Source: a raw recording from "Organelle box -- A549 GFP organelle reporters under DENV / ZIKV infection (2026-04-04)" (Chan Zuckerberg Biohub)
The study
Live A549 human lung adenocarcinoma cells, each well carrying one GFP-tagged organelle marker, were imaged in 3D on a spinning-disk confocal, uninfected or infected with Dengue or Zika virus. The GOLGA2 line has two wells per condition, with 18 fields per condition.

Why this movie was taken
It is one of many fields in a survey of organelles during infection, not chosen for what it shows. This field is from well B5, infected with Dengue virus. Left: GFP-tagged GOLGA2, a Golgi marker, as a maximum projection that may not span the cells' whole depth (gamma 0.7; the brightest parts can saturate). Right: label-free phase, one plane, reconstructed from brightfield. No channel reports which cells are infected. There are 5 frames, at 0, 6, 12, 18 and 24 h after the first; filming began a few hours after virus was added, exact delay and dose not given. Scale 0.352 µm per pixel. Cells can move, divide or detach unseen between frames. Bleaching, drift and focus are uncorrected. Fields of one well may overlap and are not independent replicates.

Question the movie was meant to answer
Do the Golgi marker's distribution and brightness, and the cells' appearance in phase, change over 24 h in a Dengue-infected well, and how does this compare with uninfected and Zika-infected wells?

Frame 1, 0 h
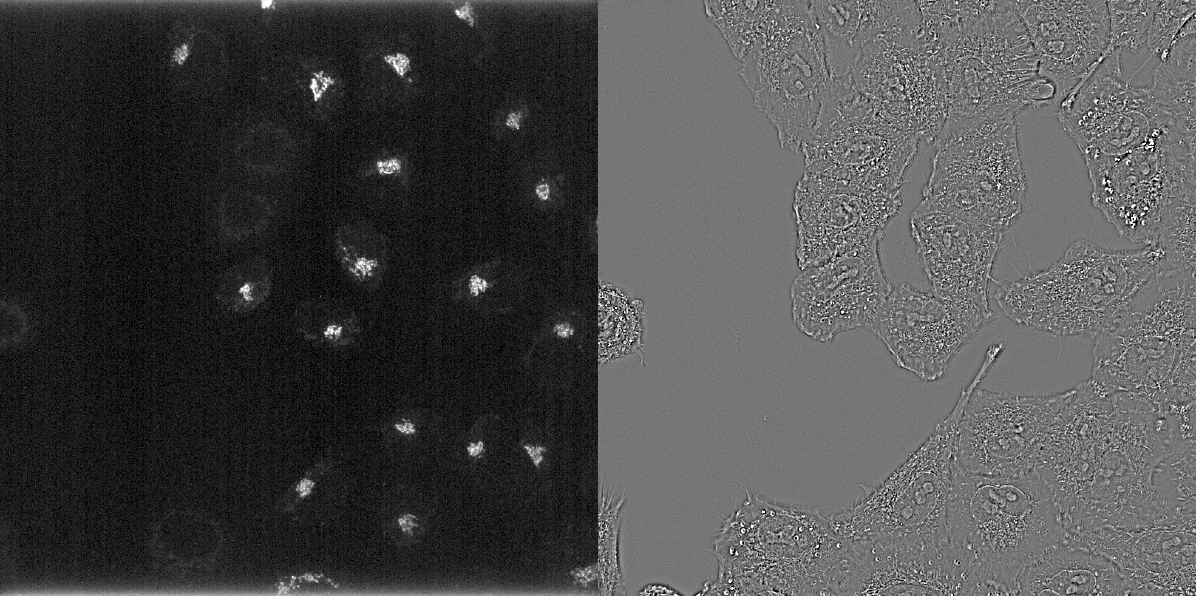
These A549 cells are lung epithelial cells carrying GFP-tagged GOLGA2 (GM130), a matrix protein on the cytoplasmic face of the cis-Golgi. With its partners it helps tether vesicles arriving from the ER and supports the linking of Golgi stacks into a ribbon, which microtubules and dynein normally gather beside the nucleus. Dengue virus depends on this pathway: from other work, it replicates on remodelled ER membranes, buds into the ER, and its particles mature through the Golgi, where furin cleaves prM. The experiment asks whether that load, or the cell's response to it, alters the Golgi.

A few hours after virus was added, most Golgi look intact: GOLGA2 sits in one compact, knotted cluster per cell, typically within about 2 µm of its own centre. A few are looser, and one cell at the lower edge already has its Golgi spread in an arc of about 27 µm beside the nucleus. Some cells show just a faint haze around a dark nucleus. They probably express little or no tagged protein, though a Golgi outside the projected depth or a dispersed one is possible; similar haze-only cells occur in an uninfected well, so the haze is not evidence of infection. In phase, most cells are flat and attached in a sheet with free edges and clear nucleoli. Two adjoining cells, each with its own nucleus and compact Golgi, carry many dense granules or small vacuoles. Granule-rich cells also occur in an uninfected well, so they do not mark infection.

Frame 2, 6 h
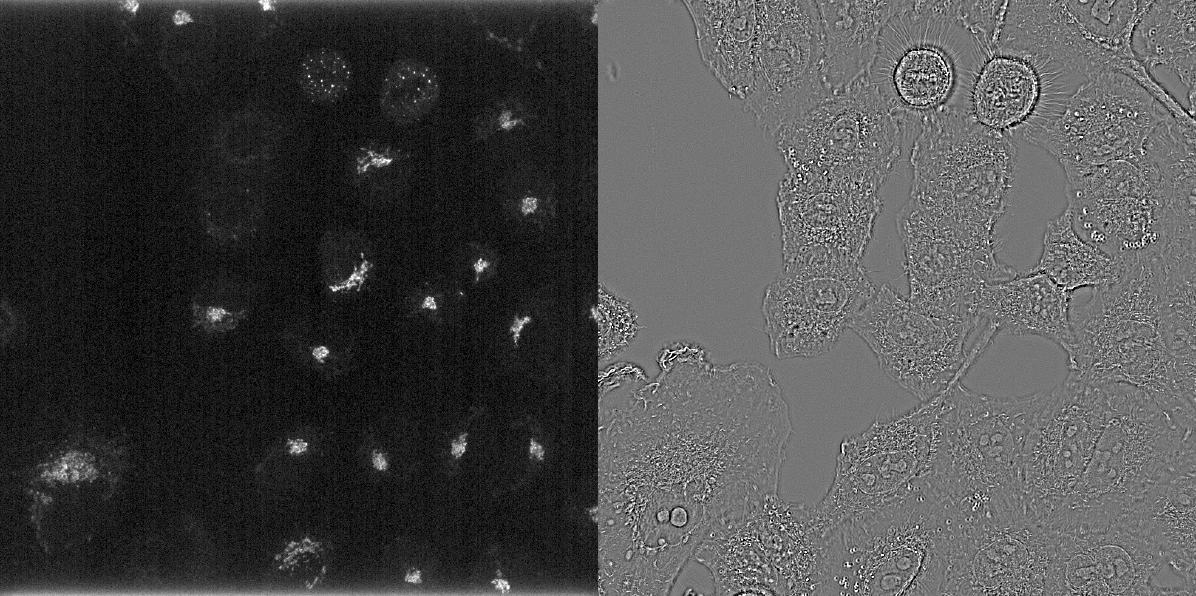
Cell division, rather than a clear viral effect, explains the most striking Golgi change. Two neighbouring cells have rounded up on radiating retraction fibres, one with a bar of what are probably aligned chromosomes, and their GOLGA2 has gone from compact clusters, in what are probably the same cells at 0 h, to scattered puncta and haze. That is mitotic Golgi disassembly: in other work, CDK1 phosphorylates GOLGA2, which favours importin-α binding and so keeps the tether p115 off [PMC6754406], helping the stacks vesiculate so daughters can share them. Lower down, two small adjoining cells, each with a compact Golgi, occupy the place of one larger cell, probably daughters of an unseen division that have already rebuilt theirs.

A very large, ruffling cell has moved into the gap with a broad, granular Golgi. Two conspicuous round bodies lie inside its nuclear outline, so they are probably large nucleoli. Its Golgi could reflect its size or stress; infection cannot be inferred. In the sheet below, the Golgi that was an arc at the lower edge at 0 h has come further into view, still loose and partly broken into pieces around its nucleus. This cell is not rounded, so mitosis does not explain it. Most other Golgi remain compact, though one has stretched into a ribbon along its nucleus. The two granule-filled cells remain attached with compact Golgi, so any stress has not been lethal.

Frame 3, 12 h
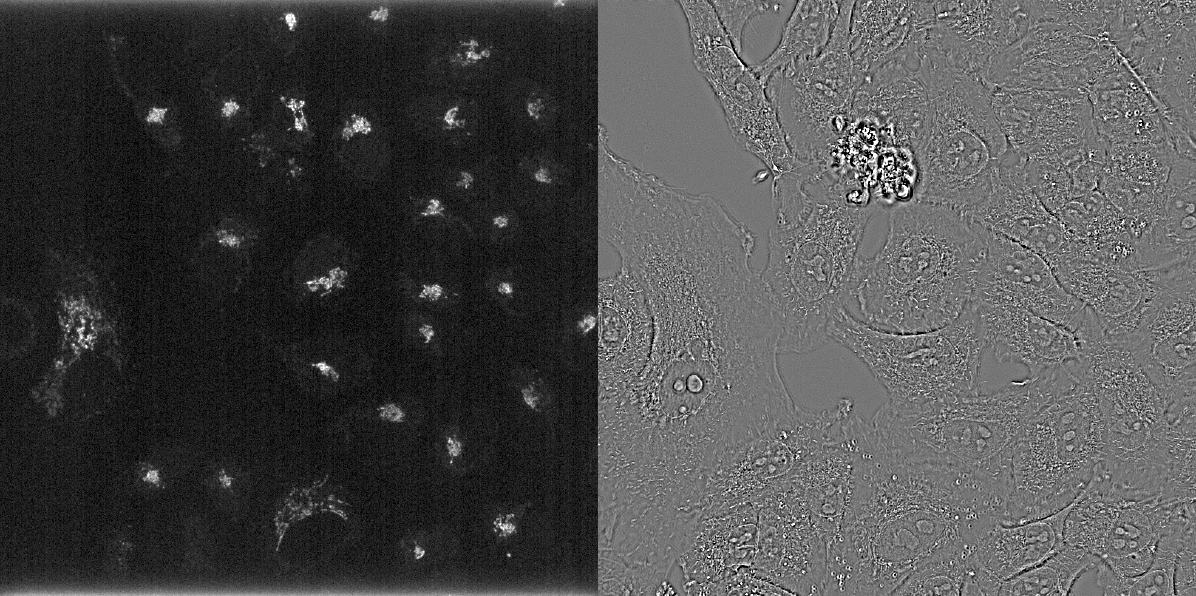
Cells have kept proliferating and filling the gaps, and one or two have died. The two mitotic cells are gone from their rounded state: flat cells with compact GOLGA2 clusters now occupy that region, as expected if daughters reassembled their Golgi, though the divisions went unseen and individual lineages cannot be traced.

Nearby lie two touching, shrunken, blebbed bodies, typical of apoptosis, each overlying a faint patch of scattered GOLGA2. They could be one cell that broke up, a pair of daughters from a failed division, neighbours, or corpses that drifted in; Dengue can kill cells, but this does not show that it did.

The large cell has spread along the free edge, and its Golgi is now coarser and more clearly fragmented, reaching nearly 50 µm along the cell. Its round bodies have stayed inside the nuclear outline, as large nucleoli would. In the sheet below, the arc-shaped Golgi present since the start is still loose strands and fragments around its nucleus, now in about twice as many pieces, so its ribbon is not regathering. The earlier stretched ribbon has shortened slightly but remains about twice as spread as a typical Golgi. The typical Golgi is no more spread than at 0 h, so no field-wide dispersal has developed.

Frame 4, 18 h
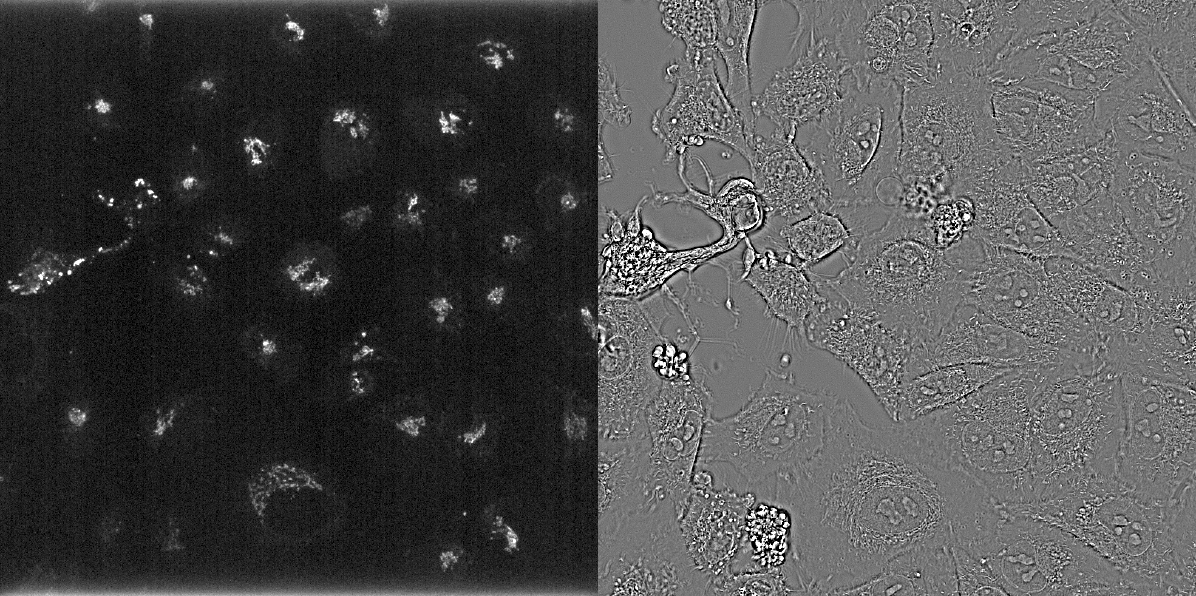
The large cell at the free edge has probably collapsed, giving the strongest Golgi change so far. What seems to be this cell is now a dense, vacuole-filled body drawn out into a taut cable that ends in a rounded knot, which could include a second cell, and cell-free substrate lies where its flat sheet had spread. Its fragmented GOLGA2 network has become haze plus bright, discrete blobs strung along the cable and in the knot. Contraction while one end stayed anchored would pull Golgi fragments out like this. The cell may be dying, since caspases cut golgins in other apoptotic cells, but some blobs could be autofluorescent lysosomes. Infection could cause this, as could other stress.

Two more blebbed, refractile corpses lie along the edge, with little GOLGA2 signal. The earlier pair has drifted and one of them has faded out of focus, so death is increasing locally, or corpses are drifting in.

A quieter change now runs through the sheet: many attached, unrounded cells have a Golgi that is more open and gapped, and the typical spread has risen from about 2.1 to 2.6 µm. Beside the collapsed cell, one cell's GOLGA2 is broken into scattered fragments. The arc-shaped Golgi is still loose, as it has been since 0 h, so a brief mitotic state is ruled out. The Golgi that stretched into a ribbon at 6 h has now opened into two lobes. Most Golgi still sit beside the nucleus, so this is loosening rather than full dispersal; without an infection marker its cause cannot be assigned.

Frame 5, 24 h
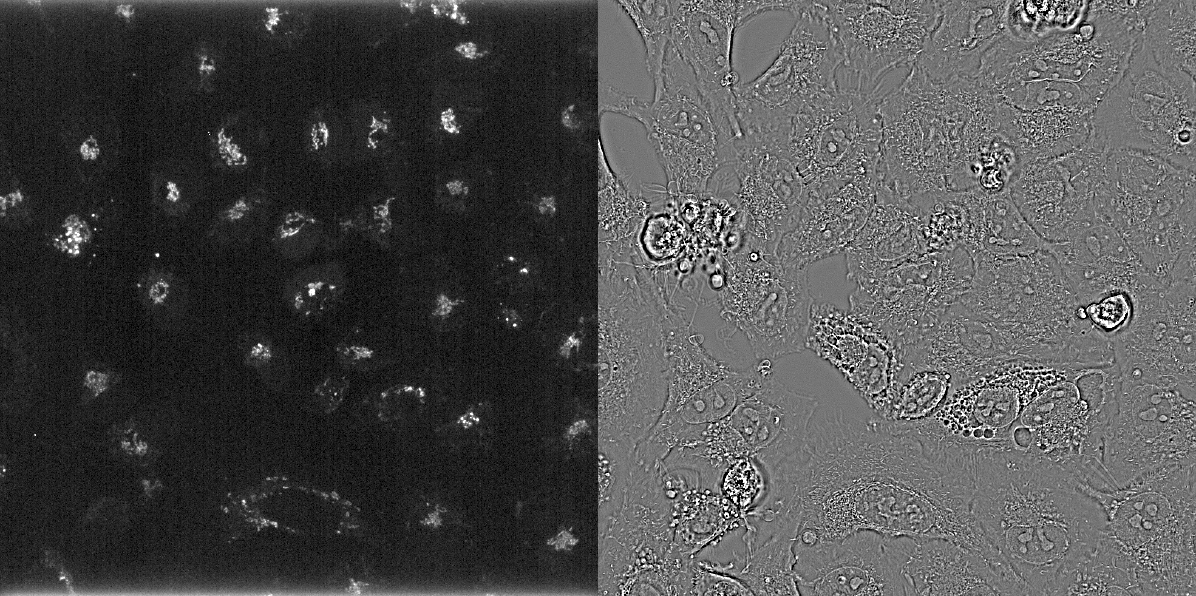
Stress is now showing in more cells, and the looser Golgi seen across the sheet at 18 h has persisted. A row of neighbours beside the gap has filled with round vacuoles or droplets within the last six hours. Some keep compact GOLGA2 clusters, while one has only faint fragments and another a loose arc with bright puncta, so vacuolation and Golgi dispersal do not go together reliably. Swollen endosomes or ER, lipid droplets or virus-induced injury could each explain the vacuoles. Cells with such large vacuoles also appear at this time in Dengue fields from this well and the other Dengue well, but not in the two uninfected fields examined, which favours a link to infection without proving it.

The collapsed cell's cable has disappeared, probably pulled in or broken, leaving a blebbed mass packed with bright GOLGA2-channel blobs. This supports death, and living neighbours have moved into part of the space. Other refractile bodies have appeared, including a small rounded, blebbing one that contains scattered puncta and is probably dying.

The long-lasting arc has opened into a sparse ring of fragments around an elongated nucleus, about 49 µm long against 26 µm at 18 h, suggesting further loss of ribbon linkage or microtubule gathering. The two-lobed Golgi has broken into separate blobs. Most others stay perinuclear, but typically more open than at 0 h: about 2.4 µm in spread, against 1.9 µm in uninfected cells at the same time. In other cell types, Dengue infection expands or disperses GOLGA2 by 48 h [PMC8648732], so a mild, early version of that response is plausible here.

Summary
In A549 cells, GOLGA2 marks the cis-Golgi, whose stacks are normally linked into a ribbon and gathered beside the nucleus by microtubules and dynein. Dengue particles mature through this organelle, so infection could disturb it; dispersal also accompanies mitosis and cell death. At 0 h most cells had one compact cluster. At 6 h two cells were in mitosis with GOLGA2 scattered into puncta; by 12 h flat cells with compact clusters occupied their place, consistent with division and reassembly. The sheet filled in as cells divided and moved in. A very large cell arrived by 6 h with a broad Golgi, which was fragmented by 12 h. It probably collapsed by 18 h, leaving a blebbed mass with bright blobs at 24 h. Corpses appeared from 12 h onward. Another cell's Golgi was a loose arc from 0 h, broke into more pieces by 12 h and opened into a sparse ring by 24 h. From 18 h many ordinary Golgi became more open, and at 24 h several neighbours were filled with vacuoles. Most Golgi stayed perinuclear.

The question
Largely answered for this field, tentatively for the comparison. Beyond mitosis and the collapsed cell, the Golgi loosened modestly across the sheet: typical spread was 2.0-2.1 µm from 0 to 12 h and 2.4-2.6 µm at 18 and 24 h, and clearly gapped clusters rose from about 6% of 16 to 63% of 35. In two uninfected fields the spread stayed near 1.8-2.1 µm and gapped clusters at about 13-29%. Two other Dengue fields, one per Dengue well, shifted the same way but less, one of them only under some measurement settings; one Zika field loosened about as much as this one. All these fields started alike. Total GOLGA2 signal per Golgi fell by about 30%, but by 20-30% in uninfected fields too, so it shows no Dengue-specific loss; bleaching, focus and saturation limit it. In phase, all three Dengue fields gained blebbed corpses and large-vacuole cells by 24 h. The uninfected fields closed into sheets with few corpses and no such vacuolated cells; the Zika field had corpses and many retracted, granular cells. With one or two fields per condition and no infection marker, this favours an infection effect but cannot assign it to any cell.

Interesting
First, the sheet-wide loosening begins between 12 and 18 h and outlasts mitosis. It could be a Golgi stress response to viral cargo or a general response to dying neighbours. I am fairly sure of the loosening, less of its cause. Measure all 18 fields per condition blind, then stain for NS3 and compare infected with uninfected neighbours in the same well.

Second, vacuolated cells are grouped at 24 h, yet their Golgi differ. This could reflect local viral spread, shared stress or uptake of debris. The grouping is clear; its cause is unknown. Stain for viral antigen, LAMP1, an ER marker and lipid droplets, and test whether infected cells cluster beyond chance.

Third, two cells with an extreme Golgi state had it early: the arc was loose before any other change, so it probably began as that cell's own trait, and the large cell's broad Golgi preceded its probable collapse. An early injury or a vulnerable state is possible, but confidence is low with cells tracked across six-hour gaps. Use denser time-lapse with microtubule labelling, measure DNA content, add a caspase reporter, and image untagged cells to check whether the blobs are autofluorescent.

